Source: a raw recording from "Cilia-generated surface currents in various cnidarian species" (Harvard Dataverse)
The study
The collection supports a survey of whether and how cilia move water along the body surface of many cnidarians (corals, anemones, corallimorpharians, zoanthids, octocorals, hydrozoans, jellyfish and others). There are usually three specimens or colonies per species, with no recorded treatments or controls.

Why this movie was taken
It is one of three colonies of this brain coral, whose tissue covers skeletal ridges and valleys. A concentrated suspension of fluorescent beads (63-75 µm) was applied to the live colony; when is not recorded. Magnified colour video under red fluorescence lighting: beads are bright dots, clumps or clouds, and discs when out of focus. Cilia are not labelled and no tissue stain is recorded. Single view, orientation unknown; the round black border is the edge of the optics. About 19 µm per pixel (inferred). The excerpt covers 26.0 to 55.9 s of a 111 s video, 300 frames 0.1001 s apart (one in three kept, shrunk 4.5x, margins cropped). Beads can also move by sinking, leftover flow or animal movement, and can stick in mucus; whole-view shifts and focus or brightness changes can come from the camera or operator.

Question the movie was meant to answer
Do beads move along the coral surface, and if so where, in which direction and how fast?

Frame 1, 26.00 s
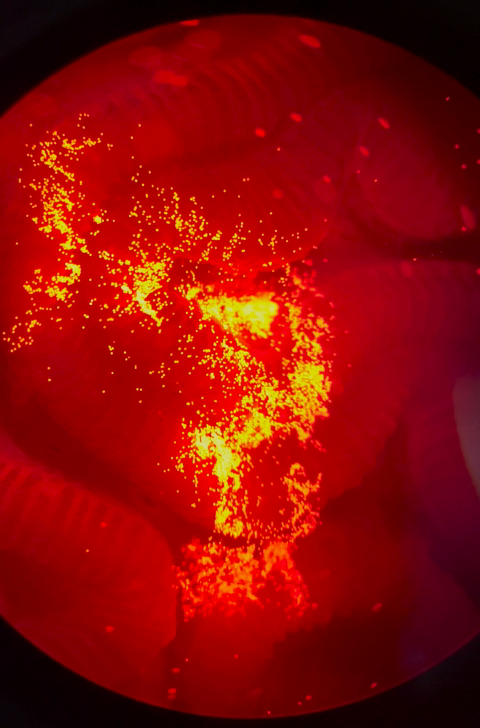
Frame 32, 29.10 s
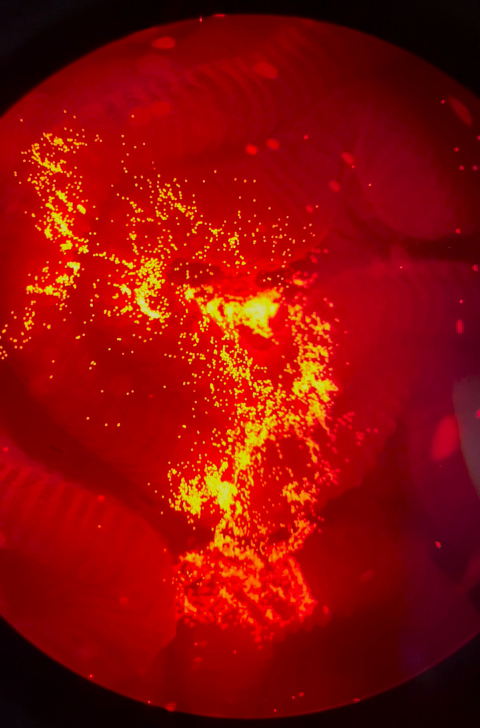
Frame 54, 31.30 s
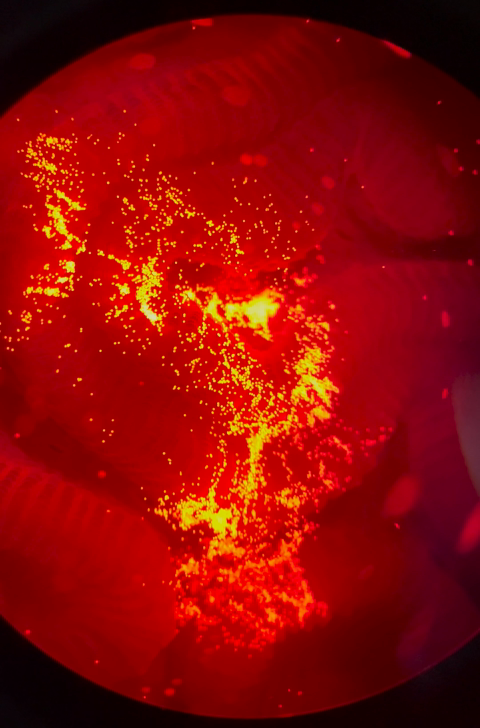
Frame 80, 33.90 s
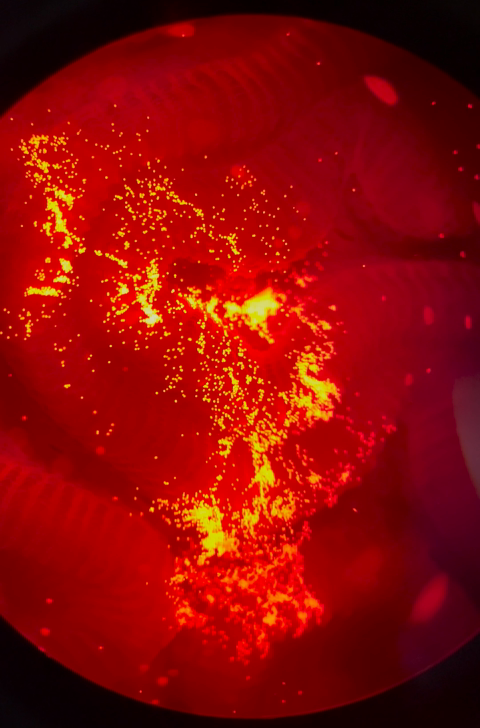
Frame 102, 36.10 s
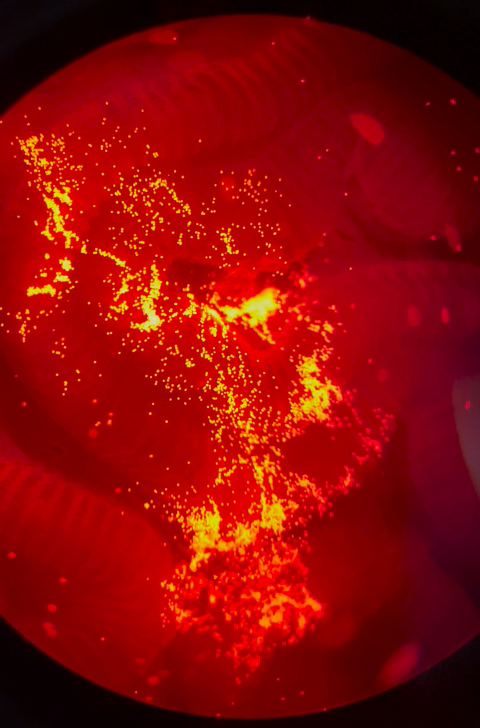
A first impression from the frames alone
A surface flow divide lies beside the recesses, so the coral sends particles away from a possible mouth line. In the frames, upper-lobe beads keep going up-left while central-lobe beads go toward the lower furrow. The mat, and a short file of beads to its left (early on), stay near the line between them. From about 40 to 44 s a diagonal line of beads runs from the left-hand clumps into the top of the lower strand, roughly where the two directions part. Other work shows that corals may sweep particles toward or away from their mouths, and some can reverse. If the recesses are mouths in a valley (inference; they are not identified), inert beads are being exported to the ridges instead of delivered for feeding. The notes mention a quiet centre but do not treat it as a line tied to anatomy.

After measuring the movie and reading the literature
Brain coral beads part at a dark recess
On one of three brain coral colonies filmed, beads move away from both sides of a dark recess that may hold mouths, and many of those on the lower side collect in a neighbouring furrow; whether cilia, slope or feeding explains this was not tested.

Not tested: cilia, slope, mouths and feeding. There is no still, tilted or food-bead control, and only 30 of 111 s is available.

What is seen is a brain coral with pleated lobes separated by dark recesses. A low-percentile projection shows, from the centre downward, a recess, an inner lobe, a shallow groove, an outer lobe and a valley leading to the lower furrow. Small dark slits in the floors of both the recess corridor and that valley look like mouths, which is inference.

The divide is real in this colony. Of tracks starting above the recess 343 of 388 move away; below it 404 of 579 near and 285 of 338 farther do. Fitted divergence is positive in all four quarters, and far above shuffled tracks. But the strongest spreading is on the inner lobe, not at the recess, and 36 of 489 same-size boxes match the recess value. The right-hand side shows no outflow, 15 recess-box tracks go in against 29 out, and the line itself runs through a stuck mat and a nearly empty gap. The diagonal of beads at 40-44 s is not a stream from the left clumps; beads stalled there.

Cilia are the likely motor, since the sides oppose each other and out-of-focus discs tend to move differently from surface beads. That disc test is noisy. Sliding down a domed colony remains possible, because beads collect in a furrow at another depth.

The functional reading is weaker. In the lower furrow 87 tracks enter and none leave upward, and bead area doubles. So many beads end in another low place beside possible mouths, not on a ridge. Yet only 4 single tracks cross from inner to outer lobe, and 45 of 84 averaged streamlines from the rim reach the furrow while 28 go left. Transfer between valleys is a lead, not a result; cleaning is equally possible.

It does not repeat clearly. In colony 2 a pit has outflow on one side (217 of 236) but not clearly on the other (56 of 126), along the drift of the water. Colony 3 shows no divide at three recesses. A dark recess does not by itself predict export.

The nearest paper opened, PMC13111671, reports flow toward and away from mouths and divergence maps in other species; in the passages read it mentions Diploria only through an earlier study. That study and Lewis and Price 1976 could not be opened and may cover this. I call it a new case of a known kind, in one colony.

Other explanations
1. Downslope sliding or sinking (about 0.2 as main cause). For: beads collect in a furrow at another depth (sharpness 1.38 against about 2.0); nothing leaves it upward (0 tracks against 87 in). Against: the start is a recess, not a crest; beads cross the groove; one tilt cannot drive both sides of a flat colony. A domed colony could; slope is unknown.
2. Leftover flow or bulk drift (0.1). Against: opposing directions for 30 s; discs tend to differ from surface beads. It may explain much of colony 2, where both go right.
3. Recess is an ambulacral (between-ridge) groove without mouths (0.35; concerns anatomy, so not exclusive). Against: slits, and a separate shallow between-lobe groove.
4. Sampling: empty recess and stuck mat (0.05 for the sign, high for the exact line).
5. Water exhaled from mouths (0.1). Not testable.

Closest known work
PMC13111671 (opened in part) is the nearest paper opened: same laboratory, bead method and dataset. Same: bead flow away from mouths, divergence analysis, transport barriers. Left as new: a divide at one recess of D. labyrinthiformis and collection in the next furrow, in one colony.
Bouderlique et al. (its ref 10; not found in the open corpus; known only through PMC13111671): Diploria among 14 coral species, surface streams linking polyps. It may already show this.
Lewis & Price 1976 (its ref 17; not opened): ciliary currents in 35 coral species, toward or away from mouths.
PMC7200650 (abstract only): ciliary vortices in Porites; different scale.
PMC13319206 (abstract only): ciliary flow in black corals; different animals.

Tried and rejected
Camera drift and repeated frames (none of note). Diagonal as a stream from the left clumps (beads stalled). Divergence size as a marker of the recess (36 of 489 boxes match it and the peak lies on the inner lobe). Recess divide as a general rule (absent in colony 3, one-sided in colony 2). Fully radial outflow (absent on the right). Single-bead proof of inner-to-outer lobe transport (only 4 tracks). Averaged streamlines (45 of 84 reach the furrow). Discs as a water control: noisy, depth unknown.

Could processing make it? The anatomy image is a low-percentile projection with local contrast; it may hide or create slit-like marks and was used for anatomy only. Averaging over time joins beads that never met, so streamlines are not paths; direction counts use single tracks and do not depend on it. The excerpt, one frame in three and shrunk 4.5x, could lose fast or clumped beads but would not make the two sides oppose. Focus and threshold could change bead area; the furrow rise holds at four thresholds.

